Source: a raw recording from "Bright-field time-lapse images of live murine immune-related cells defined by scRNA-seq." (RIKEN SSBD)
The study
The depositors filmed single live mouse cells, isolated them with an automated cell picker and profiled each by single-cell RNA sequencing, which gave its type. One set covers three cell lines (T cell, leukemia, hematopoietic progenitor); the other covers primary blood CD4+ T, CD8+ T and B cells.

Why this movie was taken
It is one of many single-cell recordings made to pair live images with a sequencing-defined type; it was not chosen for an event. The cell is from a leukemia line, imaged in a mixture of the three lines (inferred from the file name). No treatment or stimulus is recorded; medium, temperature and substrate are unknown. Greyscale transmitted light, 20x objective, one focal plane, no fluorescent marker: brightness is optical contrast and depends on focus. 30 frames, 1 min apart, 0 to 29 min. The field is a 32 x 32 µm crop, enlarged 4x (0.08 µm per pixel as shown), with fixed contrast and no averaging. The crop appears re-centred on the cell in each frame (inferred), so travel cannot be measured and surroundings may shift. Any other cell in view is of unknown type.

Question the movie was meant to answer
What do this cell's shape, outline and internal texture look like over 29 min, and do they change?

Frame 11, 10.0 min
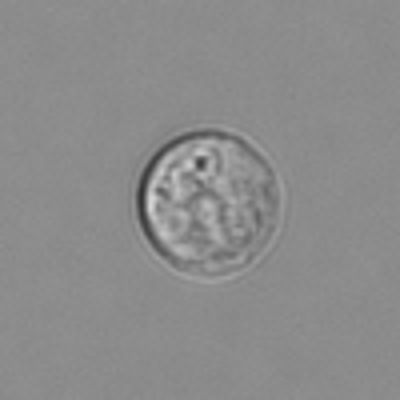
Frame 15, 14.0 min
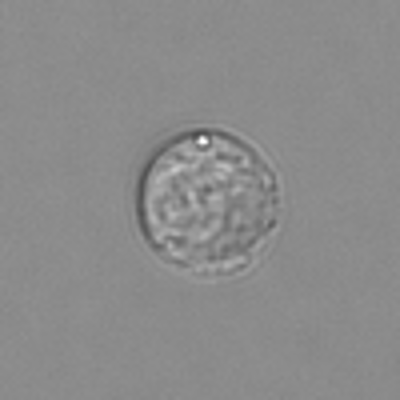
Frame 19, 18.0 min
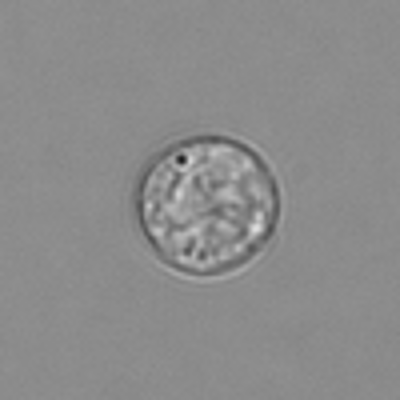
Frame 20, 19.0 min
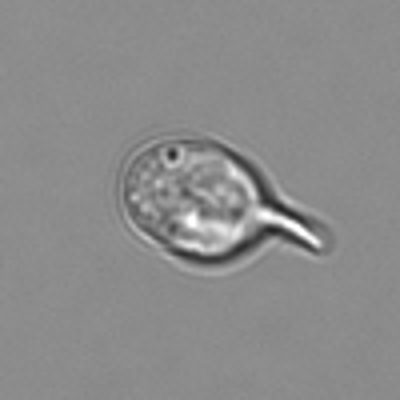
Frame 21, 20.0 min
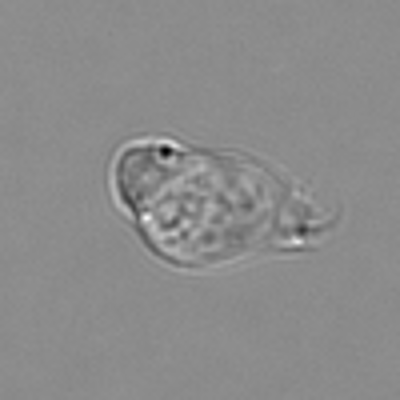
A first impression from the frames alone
The 'round' cell may keep a hidden front: the faint, scalloped flank is the side that later sends out the process. Seen: between 8 and 16 min the outline is nearly circular, but the rim is not symmetric. The former lobe side keeps a thick, dark, smooth edge in most frames. The opposite flank is thinner, and from 10 to 15 min it repeatedly shows a pale margin, beading or scallops. At 19 min the process leaves from this same half, and at 20 min the lobe bulges from the smooth half. Inference: shape symmetry was lost but cortical polarity was not. A ruffling, weakly contracted front sector could have persisted and then focused into the process. This goes beyond the notes, which treat 10 min as loss of the last polarity and the scallops as isolated blebs. Known: in other amoeboid cells, local differences in cortical tension or ruffling can precede visible symmetry breaking. Against it: a tilted or off-focus cell would also give a one-sided rim, and the rim is nearly even at 17-18 min, just before the process appears.

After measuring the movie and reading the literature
One-sided rim on round cell, cause unresolved
While one leukemia cell is round, one edge looks dark and smooth and the other faint and bumpy, and the cell later re-elongates roughly along that line, but this was seen once and lighting, focus or a tilted cell could explain it, so a hidden 'front' is not shown.

What is missing comes first: this is one round phase in one cell, with no focus series, no cortical marker and no second transition in the five movies opened. A hidden front therefore cannot be tested here, only the look of the rim.

The look of the rim is as the first reader described. The leukemia cell rounds up at about 6 min and stays nearly circular to 18 min. In 10 of 10 frames from 8 to 17 min its rim is darkest toward 145 deg, upper left, and the measurement follows when real frames are rotated. The opposite flank is pale, and its edge position is irregular in frames 11 and 13-18. The process then leaves at 344 deg and the lobe appears at 142-156 deg. The dark side lies nearer the coming lobe (about 11 deg) than the faint side lies to the process (about 20 deg), so a 'retained rear' fits better than a 'hidden front'. Specks shift between the first two frames as though the cell moved toward its process, in keeping with process = front, if the specks were still.

The cause is open. Bright-field edges depend on lighting angle and focus (established knowledge). One of two specks in the same movie is one-sided along the same axis, beyond 870 empty positions; the other is not. One of two roundish T cells keeps a dark rim in nearly the same direction without any lobe or process; the other does not, and neither halo matches. A vesicle under the rim moved 45 deg while the rim pattern stayed still, which fits fixed optics or sliding inside the cell. Roughness follows loss of rim contrast, is absent at 11 min and weak at 18 min. In frames with a lobe, the darkest rim lies near it in only 2 of 11. A further test for oblique lighting failed its own control.

I put optics with focus change at about 40%, a tilted cell or attached old rear at 35%, a ruffling front at 12%, and chance or something else at 13%. Cropping and enlargement do not explain the rim.

The record does not report it and no source paper was found. Polarity in round leukemic cells is in print (PMC7010256, opened). Label-free prediction of the exit site would be new, but is not established by one event. Rotating the dish under fixed optics, and a focus series with an actin or ERM marker across many round phases, would decide.

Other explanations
(A) Physical tilt of the cell, with the retracted lobe side kept as a lower or attached rear, about 35%. For: the dark sector takes over the lobe's direction (158 and 152 deg in frames 6-7) and matches the returning lobe within about 11 deg; lobe and process lie at different focus in the lobed frames. Against: in the lobed frames 1-6 and 20-24 the dark dipole lies within 30 deg of the lobe in only 2 of 11 (frames 6 and 21), so a dark rim is not in general a lobe marker. One event.
(B) Retained ruffling front (first reader), about 12%. For: beading, and a process about 20 deg from the centre of the faint sector. Both specks shift by about (-60, +34) px between frames 1 and 2, as if the cell moved 5.5 um toward about 30 deg, with the process at 26-38 deg: process = front is plausible for that 1 interval, if the specks were still. Against: roughness follows low rim contrast, is absent at 11 min, and is weak at 18 min.
(C) Chance agreement of the axes, or a cause not considered, about 13%.
(D) Processing: crop re-centring, enlargement and fixed contrast cannot make a directional rim, since shifting the centre hardly changes it and enlargement is not directional (inference). Frames are not averaged or repeated (smallest frame difference 3.2 grey levels), and few pixels are clipped in frames 7-19 (0-20). AVI compression is not excluded as a minor contributor to fine beading. One focal plane and 1-min sampling are the real limits.

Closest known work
PMC7010256 (opened, passages) is nearest: some spherical primary human chronic lymphocytic leukemia cells have polarized CD50/CXCR4 (12.8% and 5.2% in two patients without CpG). Same: polarity in a round leukemic cell. Different: markers and fixed-time imaging flow cytometry, no follow-up of the same cell's later protrusion. What would be left as new: seeing it without label and predicting the exit site in the same cell; neither is established here.
PMC2808253 (opened, passages): CCRF-CEM T cells without microtubules lose a stable uropod but uropod proteins still cluster. Same: rear identity without stable rear shape. Different: drug treatment, markers.
PMC8595366 (search opening only): rear of strongly polarized HL-60 cells is refractory to new inputs. Different: optogenetics in channels, cells not round.
PMC9337749 (search opening only): review of bleb positioning.
Directional memory in neutrophil-like cells is a lead from memory; the search did not return that paper.

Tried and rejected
Directional skew of internal texture as a test for oblique lighting: direction scattered (R 0.26), but synthetic shading at 320 deg was not recovered, so uninformative.
Whole-cell rotation by polar correlation: a synthetic 30 deg turn with noise was recovered, but real consecutive frames gave only 0.14-0.29 with changing signs; no whole-cell rotation is demonstrated or excluded.
Vesicle ring asymmetry as an internal optical control: contaminated by the nearby rim, weak and inconsistent for deeper spots.
Intensity roughness: front-rear difference inconsistent between frames.
Rim dipoles in other2, other3, other5: 2-3 usable frames each, none in other4.
Background brightness slope: 0.85 grey levels across the main field, too small to make the rim.
First free-centre speck measure replaced by core-centred measure with a null.
My first draft classed the finding as an artefact at 55%; lowered because 1 of 2 specks, 1 of 2 T-cell rims and 0 of 2 T-cell halos agree.

